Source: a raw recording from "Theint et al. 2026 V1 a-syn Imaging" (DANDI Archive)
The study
Lewy body dementias involve alpha-synuclein aggregates in cortical neurons and impaired visual perception. The authors inject primary visual cortex (V1) of Thy1-jRGECO1a mice with alpha-synuclein pre-formed fibrils, which seed aggregates, or a control solution, and image the awake mice through a cranial window over the following months.

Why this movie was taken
It is one of many recordings made to compare spontaneous and visually evoked activity; it was not chosen for its content and may be uneventful. Mouse 408, head-fixed, 6 months after injection; which injection it got is not stated. Upper layers of V1, depth not given. Left: two-photon fluorescence of jRGECO1a, a calcium indicator that brightens in neurons and their processes when they fire; it does not report aggregates. Right: same field, dF/F against each pixel's 30th percentile in this clip, black 0% to white +60%; faint flickering grain is photon noise. By protocol, gratings in one of 8 directions appear for 1 s, then 3 s of gray; onset times and directions are unknown. The clip is a 59.6 s excerpt, 150 frames, 0.4 s apart (4 raw frames averaged), aligned in-plane; motion in depth remains. Pixels 1.1 µm.

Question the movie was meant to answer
What activity, if any, do neurons and their processes in this field show while gratings are presented, where and when?

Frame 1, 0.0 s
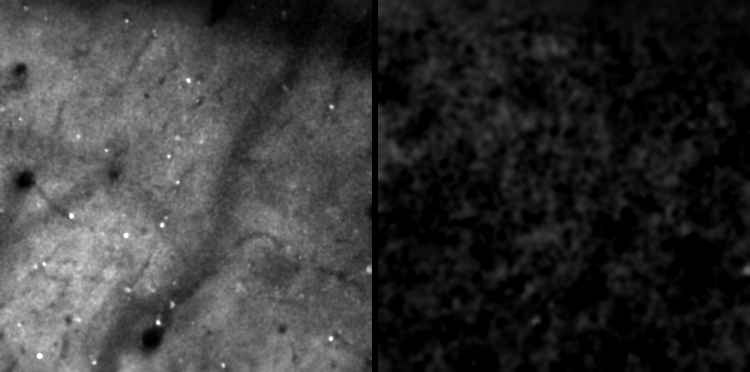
This tissue is superficial V1 neuropil, a dense felt of dendrites and axons. In Thy1 lines the indicator sits mainly in pyramidal neurons, so most of the diffuse jRGECO1a signal probably comes from their apical dendrites and axons. Few if any cell bodies stand out, which suggests layer 1 or the top of layer 2. Blood carries no indicator, so vessels appear as dark round profiles where they pass through the plane, and the broad dark band is probably the shadow of a vessel lying above. The sharp bright puncta are too small to be somata. They may be lysosomal indicator deposits or lipofuscin, and they cannot be read as alpha-synuclein aggregates.

When a neuron spikes, calcium enters through voltage-gated channels, and synaptic input also raises calcium in dendrites. jRGECO1a brightens within a fraction of a second and fades more slowly. Gratings should drive direction-tuned cells, while arousal and locomotion can lift the whole neuropil; the recording tests which of these occurs six months after injection.

At this moment the network is near its low-activity baseline: dF/F shows only weak, patchy signal, slightly higher in the neuropil of the upper left, barely above photon noise. No process or soma shows a clear transient, and whether a grating is on is unknown.

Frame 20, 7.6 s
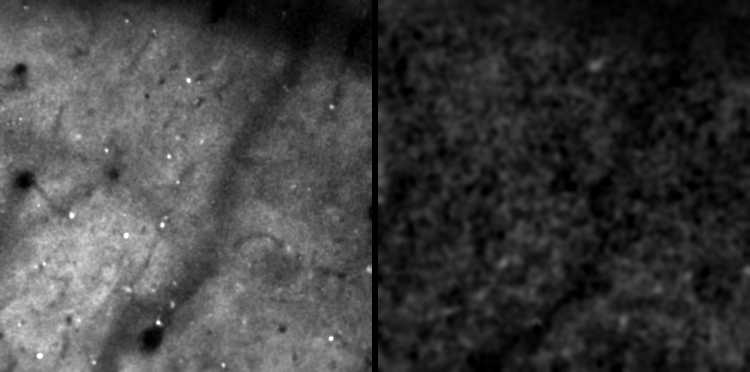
Two neurons fire in turn while the neuropil around them fluctuates by a few percent. At 5.2 s a ring about 12 µm across, with a thin process leaving it, brightens to nearly 40% dF/F in the upper-middle neuropil; it is still bright at 5.6 s and gone by 6.0 s. The dim centre fits an indicator-free nucleus, so this is probably a small pyramidal soma after a burst of spikes, and the plane must reach the top of layer 2. At 6.0 s a second ring-shaped soma, cut by the left edge, exceeds 50%, drops by 6.4 s and partly rebrightens at 6.8 s. The vessel, capillary and punctum beside it keep their outlines, which favours spiking over a focus change. By 7.2-7.6 s a weaker spot appears beside the upper vessel shadow.

The diffuse signal is raised near 0.4-0.8, 6.0 and 7.6 s and dips at 4.0 and 6.8 s, as shared synaptic input and spiking wax and wane. The darkening along the lower vessel shadow at 7.6 s fits vessel dilation or motion. The field-wide rises do not repeat every 4 s, so a grating drive is not evident yet.

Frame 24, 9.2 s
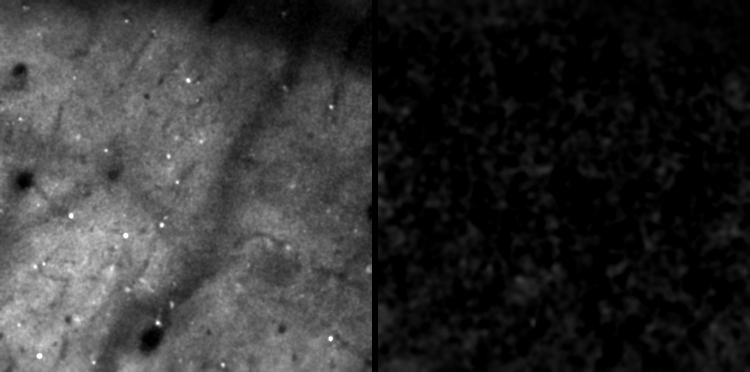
The neuropil quiets over this interval, while one small local source becomes active as another stops. The spot beside the upper vessel shadow is gone by 8.0 s, so that calcium rise was brief. A different compact spot, left of the lower vessel, brightens by roughly 12% over its surroundings from 8.0 to 8.8 s and is gone at 9.2 s, probably a dendrite or small soma crossing the plane. The left-edge neuron keeps only a weak glow at 8.0 s. Diffuse dF/F drops by 8.4 s, holds at 8.8 s, then falls to its lowest level of the interval at 9.2 s.

A fall in shared synaptic input and spiking can give a decline this fast, because in V1 cells of Thy1-jRGECO1a mice the signal halves in only 110-180 ms [PMC6181368]. The pause at 8.8 s suggests that input faded in steps rather than all at once. Successive troughs at 4.0, 6.8 and 9.2 s are about 2.5 s apart, which does not match the 4 s stimulus cycle, so the shared signal gives no evidence of a grating response.

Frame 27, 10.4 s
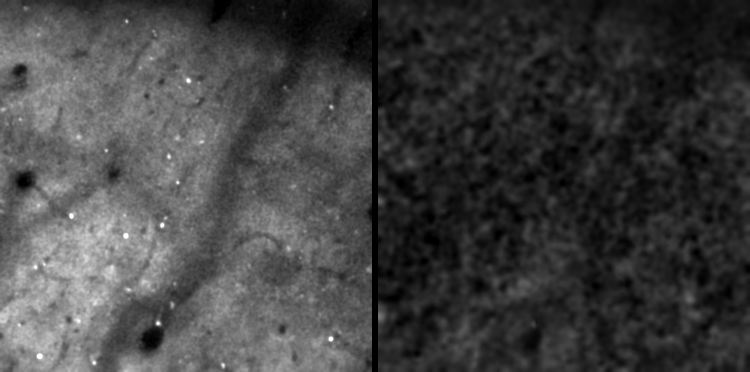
The neuropil leaves its trough and brightens together, probably because many dendrites and axons receive shared input or fire within a few hundred milliseconds. The diffuse signal is lowest at 9.6 s, recovers partly at 10.0 s, then rises across nearly the whole field at 10.4 s to roughly 8-10% dF/F, slightly more beside the lower vessel shadow. That vessel's lumen stays dark, as expected if the signal comes from neural tissue.

Vessel outlines change little through both steps. Across such fluctuations the bright puncta, which should not respond to calcium, do not brighten with the neuropil, so laser power or detector gain cannot explain the rise, and calcium is the likelier source.

At 10.0 s a thin process beside the upper vessel shadow brightens over a few tens of micrometres and is no longer distinct at 10.4 s. This could be a brief dendritic or axonal transient, or a process crossing the plane. One shared rise cannot distinguish a grating response from arousal.

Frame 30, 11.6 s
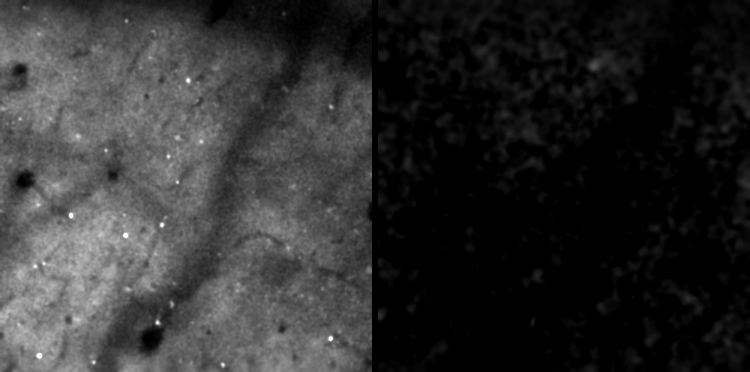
The shared neuropil rise crests at 10.8 s and collapses within 0.8 s, while a more local source near the lower vessel shadow outlasts it slightly. That source begins faintly at 10.4 s. By 10.8 s it is an elongated patch at roughly 20-25% dF/F, with a tapering extension along the shadow's edge; at 11.2 s a compact core remains as the surroundings dim, and it is essentially gone by 11.6 s. This fits a short calcium transient in a dendrite partly lying in the plane, with a second small spot to its right active at 10.8 and 11.2 s. Because the patch follows the shadow's edge, vessel movement could contribute, but the persisting core favours neural calcium.

By 11.6 s the lower and central neuropil is at or below its baseline, as expected when shared input stops. The large vessel shadow also widens and darkens from 11.2 s, about 4 s after it darkened at 7.6 s, so dilation probably deepens the dimming along it. The spot beside the upper shadow reappears at 11.6 s, also 4 s after its last appearance. Both repeats match the stimulus cycle, though one repeat is weak evidence for grating drive.

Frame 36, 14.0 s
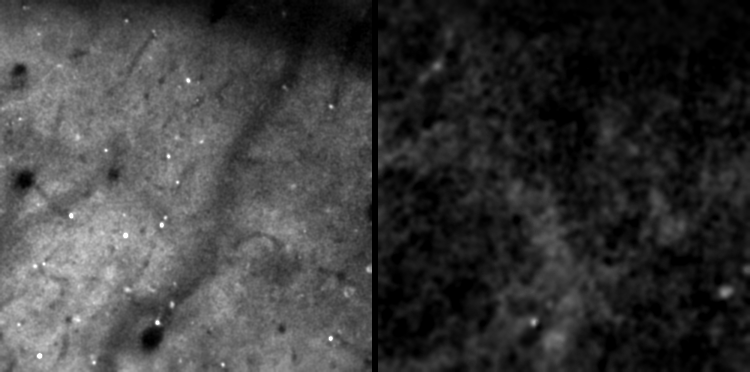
A neuron fires at 14.0 s while the neuropil recovers weakly and the large vessel narrows. Diffuse signal returns at 12.0-12.4 s, mostly in the upper tissue, nearly vanishes at 12.8 s, and climbs to about 6% by 14.0 s. Shared input could fluctuate this way, and dips only 1.2 s apart do not follow the 4 s stimulus cycle.

At 14.0 s a ring about 12 µm across, near the right edge, brightens by about 40%. Its outline is faintly traceable in the preceding frames, and the dark capillary and puncta beside it stay in place, so this is probably a pyramidal soma with an indicator-poor nucleus after a burst, not a cell carried into focus.

The band of signal along the vessel shadow has another cause. The shadow was at its widest near 11.6-12.0 s and is now narrower and paler, so tissue under its margins is less shaded; the vessel has probably constricted again after a dilation. The bright spot beside the lower vessel lies on a persistent punctum at the lumen's edge, which favours movement over calcium entry.

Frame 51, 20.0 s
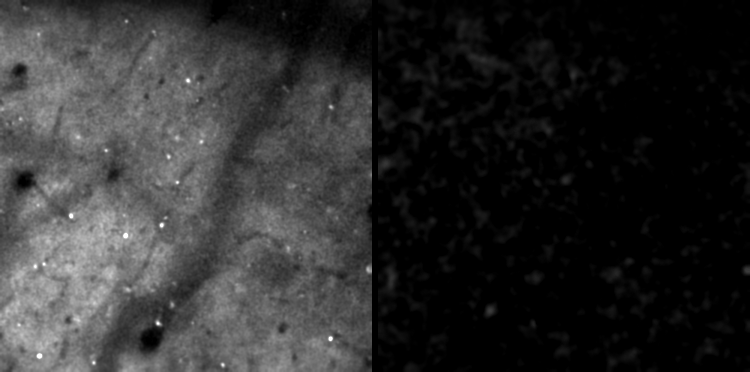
The neuropil shows several shared rises and ends this interval nearly quiet, while two local sources recur near the stimulus period. The right-hand soma dims by 14.4 s. Diffuse signal rises broadly to about 9% at 16.0 s, strongest left of the vessel shadow, falls by 16.8 s, returns at 17.6-18.0 s, and peaks again at 19.6 s at nearly 10%. It then vanishes within one 0.4 s step, except in the upper-left tissue. Vessel outlines change little, and this indicator's decay is fast enough, so shared input and spiking have probably stopped abruptly.

The spot left of the lower vessel, not on a bright punctum, is active from 15.6 to 17.2 s, fades, and returns at 19.6-20.0 s, after its earlier rise at 8.0 s. The spot beside the upper shadow brightens at 19.2-19.6 s, about 12 s after it was active at 7.6 s and 8 s after 11.6 s. Both are probably dendrites or small somata partly in the plane. Recurrence at multiples of about 4 s fits grating-driven responses that skip some directions, but without onset times this is suggestive only.

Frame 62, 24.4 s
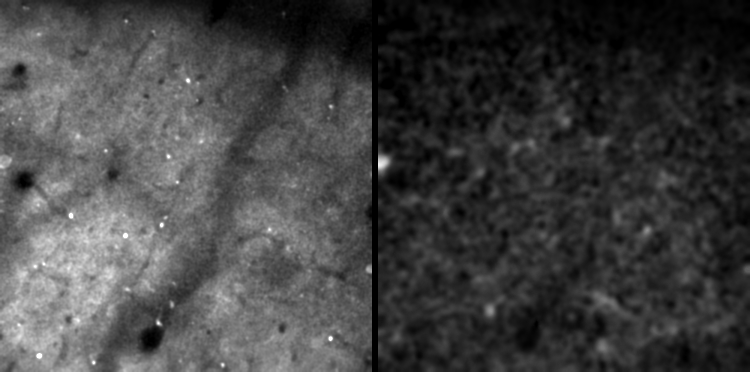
The network falls silent, idles through small shared fluctuations, then rises together as the left-edge neuron fires again. Diffuse dF/F is almost absent at 20.4 s, rises weakly at 20.8-21.2 s and 22.4-22.8 s, and nearly vanishes at 23.6 s with vessels little changed, consistent with reduced shared input. One compact spot in the upper neuropil is active there and gone by 24.4 s, probably a brief dendritic or axonal transient.

At 24.4 s the neuropil brightens broadly to about 10%, a short curved process lights up to the right of the lower vessel, and the ring-shaped soma at the left edge again exceeds 50%. It is the same cell that fired at 6.0 s, with the same dim nucleus, while the adjoining vessel, capillary and punctum are unchanged, so spiking is much likelier than a depth shift. Its 18 s gap shows no simple tie to the 4 s cycle.

The spot left of the lower vessel returns at 24.0-24.8 s, after activity at 16.0-16.8 and 19.6 s. This strengthens the case for stimulus locking, although onset times are lacking.

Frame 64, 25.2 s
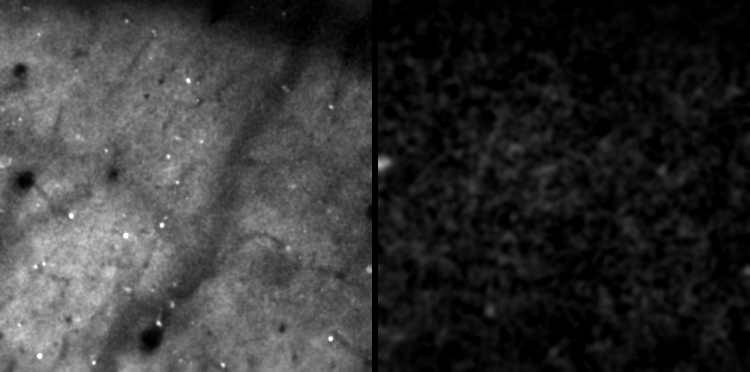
The shared neuropil rise weakens within 0.8 s, while the soma at the left edge stays active longer. Diffuse dF/F falls from about 10% at 24.4 s to a few percent by 25.2 s, least around and below the lower vessel. The curved process right of that vessel is reduced to a faint patch by 24.8 s, as expected for a brief dendritic or axonal transient.

The soma is still near 50% at 24.8 s and about 40% at 25.2 s. Somatic jRGECO1a signal in V1 of Thy1 mice halves within 110-180 ms of the last response [PMC6181368], so a plateau this long means the neuron probably keeps firing. Its ring outline and the vessel beside it hold their position, which argues against the cell leaving focus. The spot left of the lower vessel fades gradually, which likewise suggests continued weak firing there. One small patch in the right-hand neuropil is brightest at 24.8 s, after the shared rise, probably a separate local transient.

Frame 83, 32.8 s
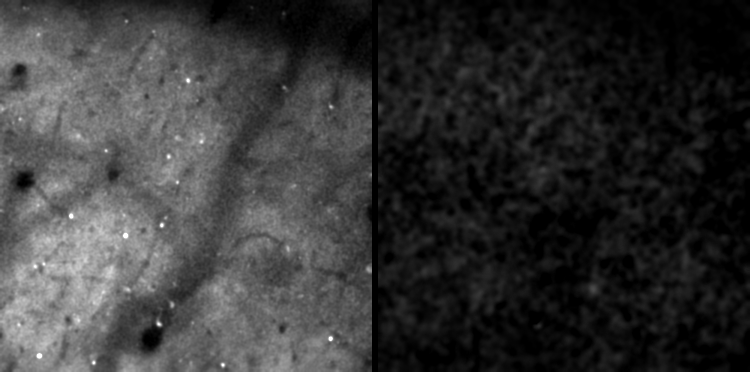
The left-edge neuron fires once more, the neuropil stays low for several seconds, and then it rises together. The soma has dropped to 16% at 25.6 s but returns to 45% at 26.0 s, a second burst, and dims by 26.4 s. Diffuse signal is almost gone at 27.2-28.0 s and faint through 31.2 s, the longest quiet spell yet, consistent with little shared input or spiking. At 31.6 s dF/F is raised across nearly all the tissue; it is cleared by 32.4 s, and a weaker rise follows at 32.8 s. A spot at the left edge at 31.6-32.0 s lies well above the soma and is a different source.

The spot left of the lower vessel is active at 28.4-28.8 s and most strongly at 31.6-32.0 s, so it has peaked near 16.8, 19.6, 24.4, 28.4 and 32.0 s, on average every 3.8 s. The spot beside the upper shadow reappears at 31.2-31.6 s, 12 s after 19.2 s. This recurrence supports grating-driven activity in these two sources. The shared neuropil rises keep no such rhythm, fitting arousal or spontaneous activity at least as well.

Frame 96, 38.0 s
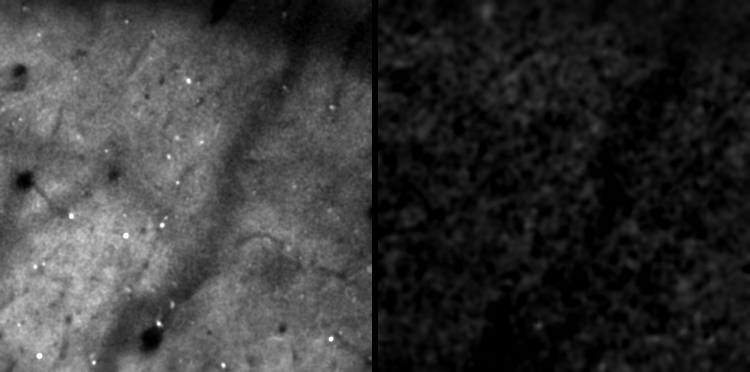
The neuropil fades to near silence, then recovers together, with no clear somatic response. Diffuse dF/F falls stepwise from 32.8 s to almost nothing at 35.6 s, returns weakly by 36.4 s and covers most of the tissue at 37.2 s. The vessels that pass through the plane hold their outlines, so a fall and return of shared input and spiking is the likelier cause, at only a few percent dF/F.

By 38.0 s upper-left neuropil stays raised and a compact spot appears near its upper border, where similar signal was present at 2.4-3.2 and 12.4 s. It is probably a local dendritic or axonal transient. The large vessel's shadow darkens and widens at 38.0 s. It has been widest late in almost every 4 s block, near 3.6, 7.6, 11.6, 15.6, 19.2 and 31.6 s among others, so the vessel is probably dilating with each stimulus cycle.

The spot left of the lower vessel barely rises, near 36.4 s, and the one beside the upper shadow is silent. Skipped cycles fit direction-selective sources as well as unreliable ones.

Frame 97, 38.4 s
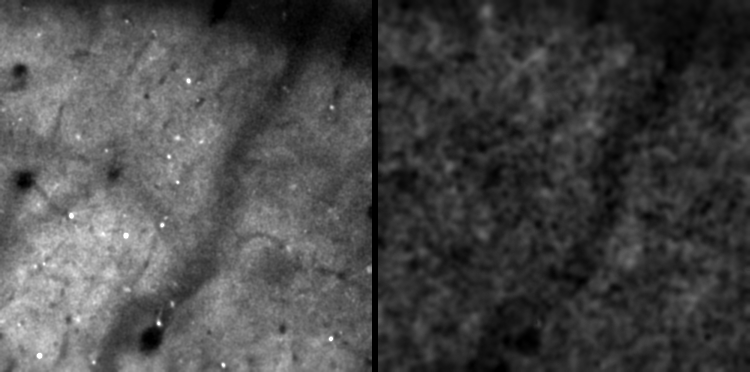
The neuropil brightens together within one 0.4 s step, probably because many dendrites and axons receive shared input or fire at once. Diffuse dF/F climbs from a few percent to roughly 10-15% on both sides of the vessel shadow, the largest shared rise so far. The lower vessel's lumen stays dark, as expected for a neural source, and the shadow stays dark because the vessel above is still wide.

The vessels in the plane hold their outlines, and the step is far larger than the small brightness changes that accompany depth motion in this tissue, so calcium is the main cause. The rise had begun by 37.2 s, so this is probably a stronger burst within an already active period.

Stronger local signal, near 20%, appears in a patch beside the curved capillary, and a short curved process lights up farther up on the same side of the shadow. These are probably dendritic or axonal transients. The spot at the upper border persists and strengthens. No soma is clearly active, and the shared rise alone cannot separate gratings from arousal.

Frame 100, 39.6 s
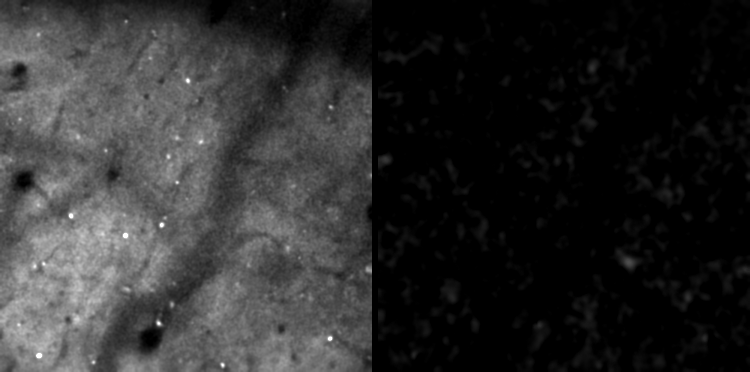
The shared neuropil activity subsides while the left-edge neuron fires its next burst. Diffuse dF/F declines gradually from 38.4 to 39.2 s, then falls to near zero by 39.6 s. Falling input explains the slow phase. The last step needs no optical cause, because in V1 cells of these mice the signal halves in 110-180 ms [PMC6181368]. The vessel shadow is at its widest at 39.2-39.6 s, so dilation probably adds dimming along it.

The profile at the left edge is the ring-shaped soma that was active at 6.0 and 24.4-26.0 s. It is near 50% at 38.8 and 39.2 s and almost gone at 39.6 s, with its vessel and capillary in focus throughout, so this is a recurring spiking neuron. The patch beside the curved capillary condenses to a bright spot by 39.2 s and remains weakly at 39.6 s, which favours dendritic or axonal calcium over the shared rise alone. A spot in the left neuropil coincides with a punctum that brightens and vanishes with it; an active bouton or a deposit passing through focus are both possible. The soma's bursts keep no 4 s spacing.

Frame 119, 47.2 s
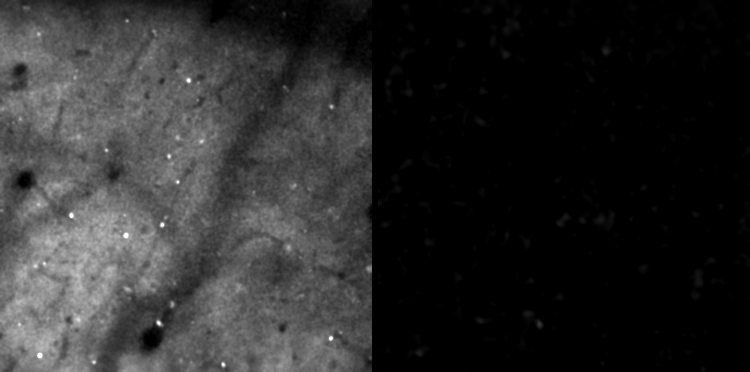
The V1 network reaches its lowest activity so far at 40.4-41.2 s, then shows short shared rises and two clear local bursts before quieting again at 47.2 s. At 42.0 s weak signal appears left of and along the vessel shadow. Much of the band is vascular: the shadow is far narrower at 41.2-42.8 s than at 39.6 s, so tissue beneath its margins is less shaded as the vessel constricts. At 44.4-45.2 s the neuropil brightens on both sides while capillaries stay visible, which fits shared dendritic and axonal calcium, and a weaker rise follows at 46.4 s.

The ring-shaped soma in the upper-middle neuropil that fired at 5.2 s fires again at 44.4-44.8 s. A star-shaped source with processes reaching over about 40 µm starts at 44.4 s in the upper-left neuropil, peaks near 45% at 45.2 s and leaves only a faint trace at 46.0 s. It is probably a branching dendrite or a cell partly in the plane, with a persistent punctum at its centre.

The spot beside the upper shadow is active from 42.8 to 44.4 s, strongest at 42.8 s, close to 12 s after 31.2 s, which again fits the stimulus cycle.

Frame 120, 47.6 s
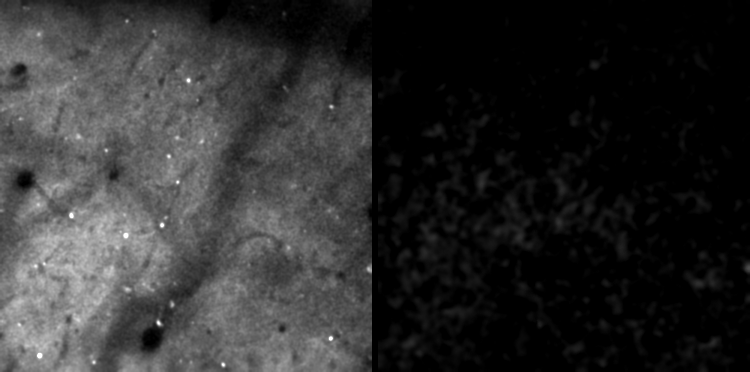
The neuropil begins a weak, shared rise from near silence, with no soma standing out as a clear source. Diffuse dF/F was almost absent at 47.2 s; by 47.6 s it reaches a few percent in a broad patchy band through the middle and lower tissue, densest left of the vessel shadow, while the upper tissue stays near zero. A small increase in shared input or spiking could cause this. A slight depth shift may add to the uneven spread, because some puncta fade or appear. The main shadow holds its position, and its lower part stays dark in dF/F.

A faint spot returns beside the upper shadow, where a source was active at 19.2, 31.2 and 42.8 s, but it is too weak here to weigh much. The spots beside the lower vessel at 47.2 s, which lie on or near persistent puncta, are gone, and one at the right edge also matches a punctum; movement explains these at least as well as calcium. One weak step says nothing about grating timing.

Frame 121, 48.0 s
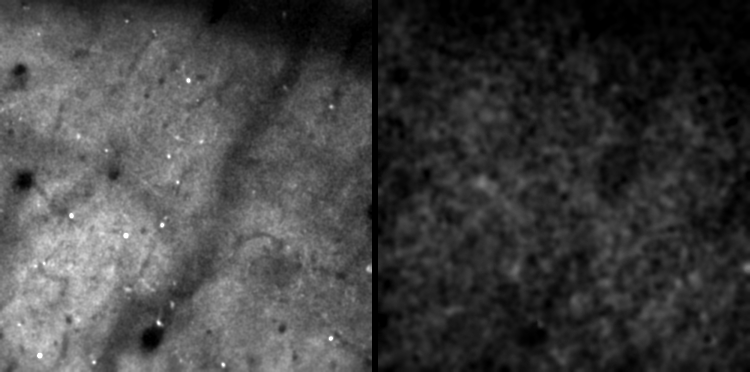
The neuropil's weak rise becomes field-wide within one 0.4 s step, probably because many dendrites and axons receive shared input or fire together. Diffuse dF/F reaches roughly 10%, now including the upper tissue that was near zero at 47.6 s. The lower vessel's lumen and part of the upper shadow stay darker, as expected if the signal comes from neural tissue. This supports real activity behind the earlier patchy onset.

The main vessels hold their outlines, and depth motion in this tissue accompanies brightness changes of only a percent or two, so it cannot account for a step this large.

Two local patches are only slightly brighter than their surroundings. One, beside the small left-centre vessel, could be vessel movement; the other, left of the lower shadow, may be a weak dendritic or axonal transient. The persistent right-edge spot still matches a punctum. No soma is clearly active. This rise follows the one at 44.4-45.2 s by about 3 s, so the shared signal gives no support for grating locking.

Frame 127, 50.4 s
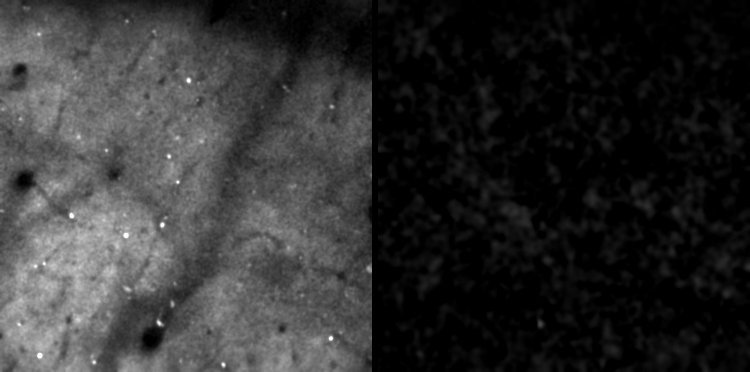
The shared neuropil activity wanes unevenly, as if weak input persists and then stops. Diffuse dF/F drops after 48.0 s and stays low but patchy through 49.6 s. It is slightly fuller through the central tissue at 50.0 s, then falls to near 1% by 50.4 s. That last step is within the speed of jRGECO1a decay in these mice, and vessel outlines do not change with it, so input has probably stopped.

The ring-shaped soma near the right edge, which fired at 14.0 s, brightens again at 49.2 s by roughly 20%, with its outline and the capillary beside it unmoved. One compact source beside the vessel shadow outlasts the general decline: visible from 48.4 s, briefly elongated at 48.8 s, faint at 50.0 s and then gone. No persistent punctum matches it, so repeated firing in a dendrite or axon is likely, though vessel movement is possible. The spot left of the lower vessel is weakly active from 48.4 to 49.6 s, 16 s after its peak at 32.0 s, which keeps its roughly 4 s timing. By contrast, the spot at 48.8 s on the curved capillary matches a punctum, which favours refocusing.

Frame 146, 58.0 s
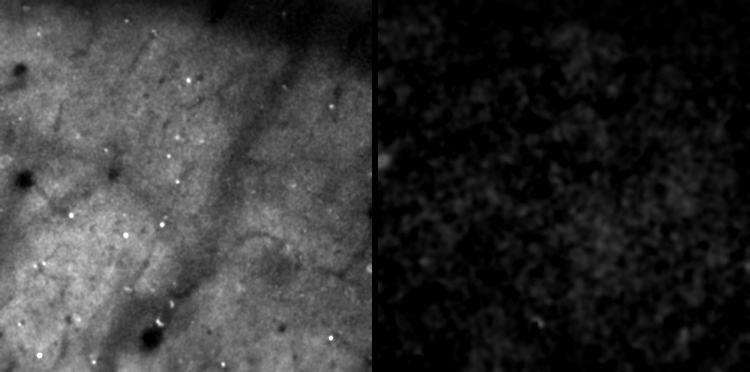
The superficial V1 network is mostly quiet here, with one modest shared rise and one more burst from the left-edge neuron. Diffuse dF/F reaches a few percent at 51.6 s, mainly in the lower-right and upper-left neuropil, and only the upper-left part remains at 52.8 s. It then rises across most of the tissue at 53.2-54.0 s, about as strongly as at 44.8 s, with several compact spots at 53.6 s, and fades by 54.4 s. Little shared signal follows until a faint rise at 57.6-58.0 s, strongest right of the vessel shadow; the field is almost empty at 56.4-56.8 s.

The ring-shaped soma at the left edge brightens to about 30% at 57.6 s, before the diffuse signal peaks, and is dimmer at 58.0 s. This is its fourth period of activity, after 6.0, 24.4-26.0 and 38.8-39.2 s, at intervals of 14 to 19 s, so it fires sparsely and without an evident 4 s rhythm.

The spot left of the lower vessel is active at 51.6-52.4 s, about 4 s after 48.4 s and 20 s after 32.0 s, consistent with stimulus locking. The spot beside the lower vessel lies on persistent puncta, favouring movement.

